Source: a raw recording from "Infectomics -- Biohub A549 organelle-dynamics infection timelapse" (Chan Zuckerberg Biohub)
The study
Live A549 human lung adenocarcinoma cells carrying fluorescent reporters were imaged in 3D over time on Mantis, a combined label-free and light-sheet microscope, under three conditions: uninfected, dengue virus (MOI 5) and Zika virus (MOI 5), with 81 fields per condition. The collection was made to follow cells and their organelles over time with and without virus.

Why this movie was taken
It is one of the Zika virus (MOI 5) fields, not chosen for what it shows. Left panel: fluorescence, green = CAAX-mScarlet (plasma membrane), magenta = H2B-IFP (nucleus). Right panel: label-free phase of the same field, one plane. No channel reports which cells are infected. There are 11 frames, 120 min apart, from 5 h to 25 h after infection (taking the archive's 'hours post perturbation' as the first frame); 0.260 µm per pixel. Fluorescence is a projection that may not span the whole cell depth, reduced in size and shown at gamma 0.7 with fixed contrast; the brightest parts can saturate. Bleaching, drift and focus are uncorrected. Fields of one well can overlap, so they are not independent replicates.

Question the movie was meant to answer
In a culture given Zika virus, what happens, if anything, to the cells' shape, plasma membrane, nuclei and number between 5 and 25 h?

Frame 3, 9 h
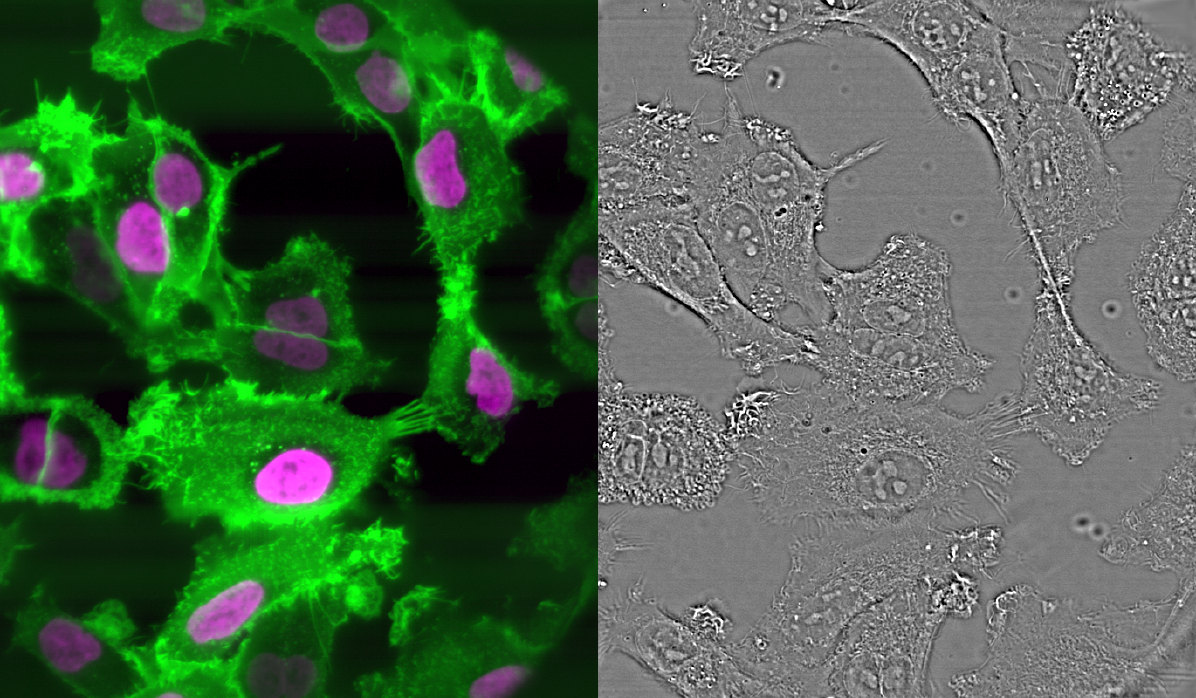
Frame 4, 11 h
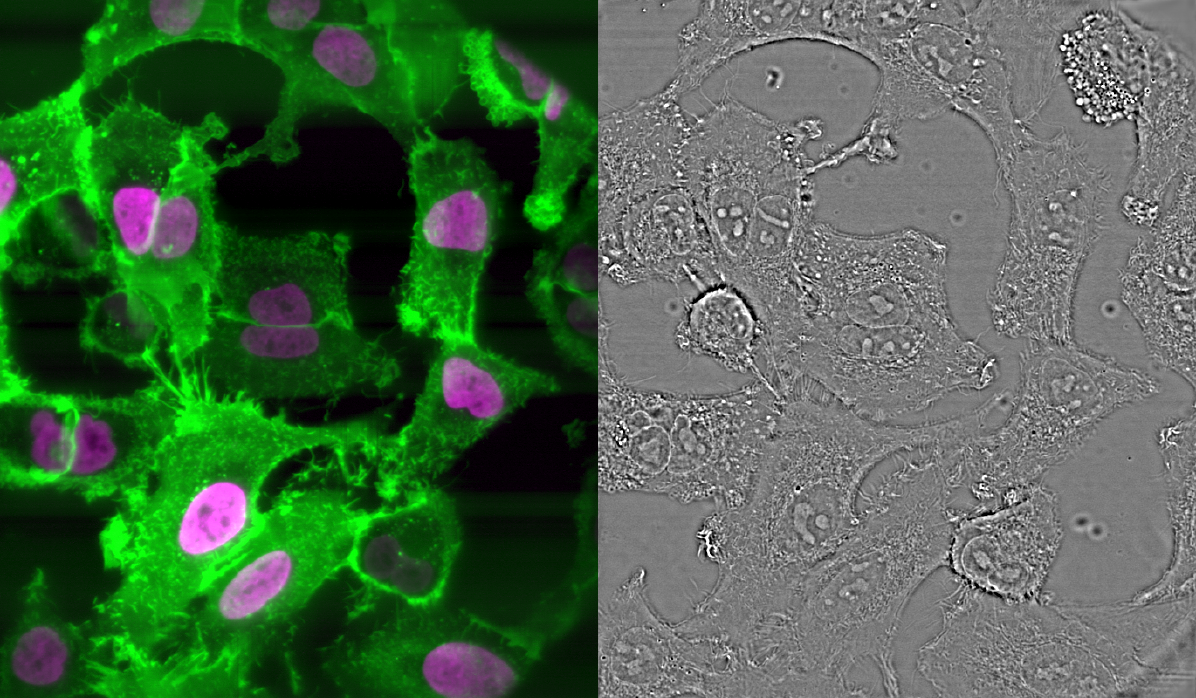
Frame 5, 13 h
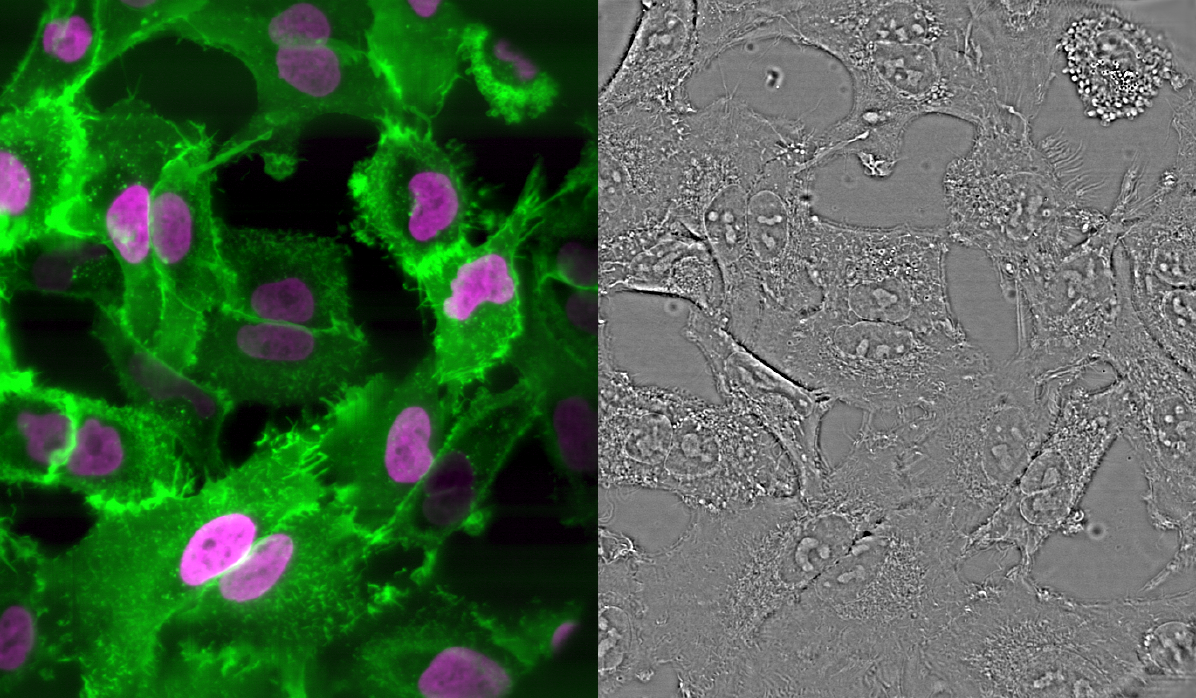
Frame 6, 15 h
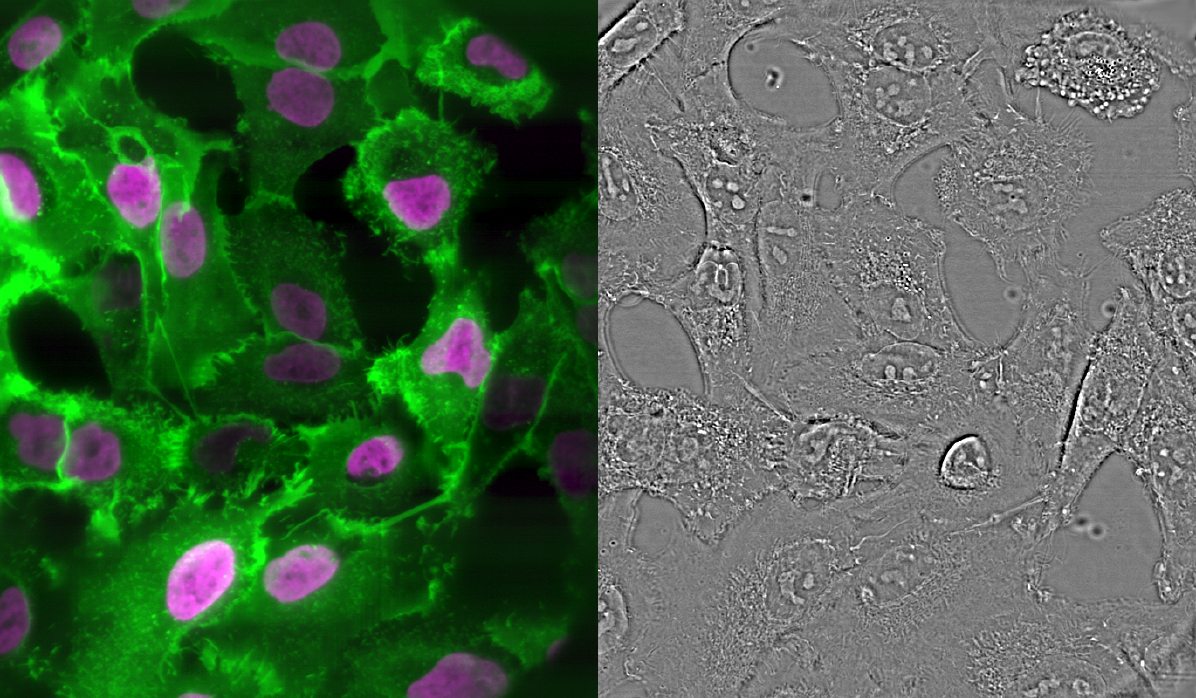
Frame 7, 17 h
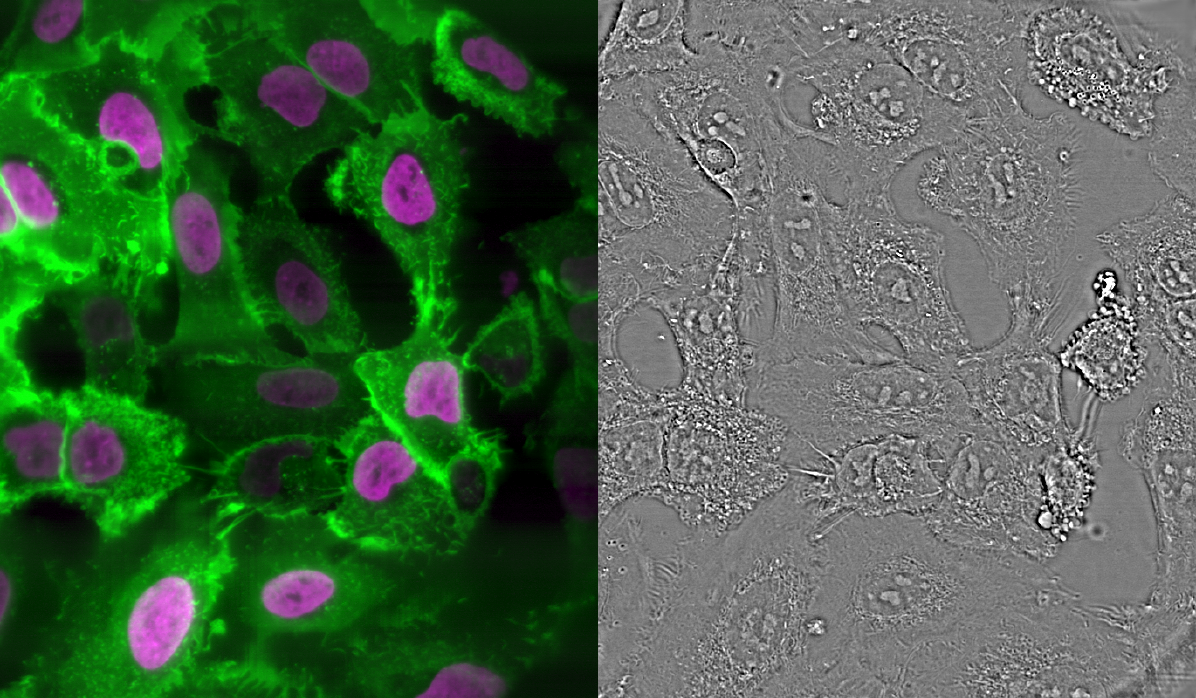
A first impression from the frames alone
A division may have been missed at 11-13 h, which would make the hooked-nucleus cell and the shrinking cell above the left pair sisters with the same fate. Seen: one H2B-dim nucleus lies here at 9 h. Its cell is compact with a steep phase margin at 11 h. At 13 h two similarly dim nuclei lie in the same area, one still above the left pair and one drawn out toward the gap on its right. The second appears to become the hooked-nucleus cell from 15 h. Both cells later contract, curve their nuclei around CAAX puncta and stay compact. The notes read the 11 h contraction as retraction, but rounding into mitosis would explain both the extra nucleus and the matched dimness. Inference: sisters could share inherited stress, viral load or low reporter expression. Against this, the 11 h chromatin is not visibly condensed, and the second cell could have crawled in.

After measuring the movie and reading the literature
A cell probably divided unseen between two frames
Two faintly labelled cells in a culture given Zika virus are probably sisters from one division hidden between the 9 h and 11 h pictures; both end up compact, but nothing here shows that shared ancestry or infection is the reason.

What could not be tested comes first: no frame, 3D stack or overlapping field shows the division itself, and no channel reports infection, so neither condensed chromosomes nor inherited virus can be checked. The claim concerns one pair of cells.

The first reader suspected a missed division in a cell with faint histone label. That is probably right, but two hours earlier than proposed. At 9 h the cell has one interphase nucleus. At 11 h two faint nuclei are already there, one in a flat cell and one in a rounded cell beside the gap. Both are uncondensed and kidney-shaped. The rounded cell is therefore not a mother entering mitosis; it is best read as a daughter still re-spreading.

Histone signal supports this. The single nucleus holds 44.8 thousand units at 9 h; the two at 11 h hold 0.43 and 0.41 of it, while four of four reference nuclei keep 0.89-1.23. The flat nucleus also loses a third of its area. No other faint nucleus lay within about 100 um inside the field at 9 h.

Several measurements pull the other way. The 11 h sum is 15% short, or 29% with a cruder mask. The sum then rises to 1.30 of the mother at 13 h and 1.25 at 15 h, and the rounded cell's nucleus alone nearly doubles between 11 and 13 h. Haze, new synthesis, a thick cell leaving the projection, or a mistaken link could do this. A cell crawling in from the edge, 33 um away, stays possible. I put division at about 80%. One-to-two nuclear steps with mitosis hidden between frames are seen in four of five other movies, uninfected ones included.

The shared fate is weaker. Both cells are compact by 21-25 h, by eye, but one nucleus is hooked from 13-15 h and the other bends lastingly only at 23-25 h. A third faint cell without known kinship is also compact with a bent nucleus. Of three other sister pairs, none compacts: an uninfected faint pair stays spread for 16 h, one nucleus notched; a Zika-field pair bends without compacting over 6 h; an uninfected pair stays spread, late tracking uncertain. Inherited state, low adhesion, shared place and chance cannot be separated.

No paper accompanies the record. Sister resemblance in cycle and death timing is established. What remains is a lineage correction: these two cells should be treated as a likely clone, not as two independent responders.

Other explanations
1. A second dim cell crawled in from the edge, or out of projection depth, between 9 and 11 h (about 17%). For: 33 um in 2 h is feasible; the 13-15 h sum of 1.25-1.30 exceeds one mother; the rounded cell may be under-measured. Against: the resident nucleus (upper one, not rounded) itself falls to 0.43 in H2B and 0.65 in area in that step.
2. Retraction at 11 h with no division and no second cell (about 3%). Against: two nuclei present at 11 h.
Separately, for the later shape:
3. Compaction due to inherited virus, stress or expression state (about 7%, untested). For: sister resemblance is known elsewhere. Against: 1 pair; bending lags by about 8 h; a third dim cell without known kinship does the same; 0 of 3 other pairs compact.
4. Nuclear bending as a Zika effect (about 10%, untested). Against: an uninfected dim pair has a notched nucleus at 13-19 h; Zika-field 002004 sisters bend without compacting.
5. Bending as ordinary post-mitotic shape or wrapping round a perinuclear organelle cluster (about 60%, inference).

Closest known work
Nearest: PMC6303304 (passages opened): leukemia sister cells, cycle durations correlate (r 0.85) and time-to-death of sisters correlates. Same: sisters share fate. Differs: drug not virus, many pairs, death not compaction.
PMC9413677 (passages opened): states that sisters resemble each other, with synchronised division and fate. Differs: fibroblasts, no virus.
PMC10754076 (passages opened): Zika concentrates ER in perinuclear compartments of 50-300 um2. Same: a perinuclear mass might indent a nucleus (my inference). Differs: ER and viral markers, not CAAX; no sisters in the passages read.
PMC9431523 (passages opened): impedance course of Zika effect on A549; population readout, no lineage.
PMC6848270 (abstract only): TRAIL resistance reported as nonheritable.
Searches 29 and 34 returned no infected-sister paper among their first hits; not proof of absence. What is left as new: only the lineage correction for this one clone.

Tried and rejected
Mitosis at 11-13 h: rejected, two interphase nuclei already at 11 h.
Fading as the cause of the halving: rejected, 9-11 h references 1.04, n=4; the large fade, 0.70-0.74 in the other five movies, is at 5-7 h.
'Second dim cell already present at 9-11 h': formally met at 11 h, not at 9 h; read as a product of division because both nuclei are below half.
Automatic finder: missed the target, because its mask split the 9 h nucleus beside a bright one, and gave false hits on touching nuclei; it is not an unbiased detector. Its first run gave no output.
5 h nucleus: 88k in a check, beside a bright neighbour; the seeded measure failed, so not used.
Projection, reduction and gamma: a depth-limited projection could lower the rounded cell's 11 h value and could hide a second cell at 9 h; it would less easily halve the flat upper nucleus. Gamma was inverted approximately and 8-bit rounding is coarse for dim nuclei. The 2 h sampling is what hides mitosis.
Not measured: cell footprints, field overlap, 3D stack.

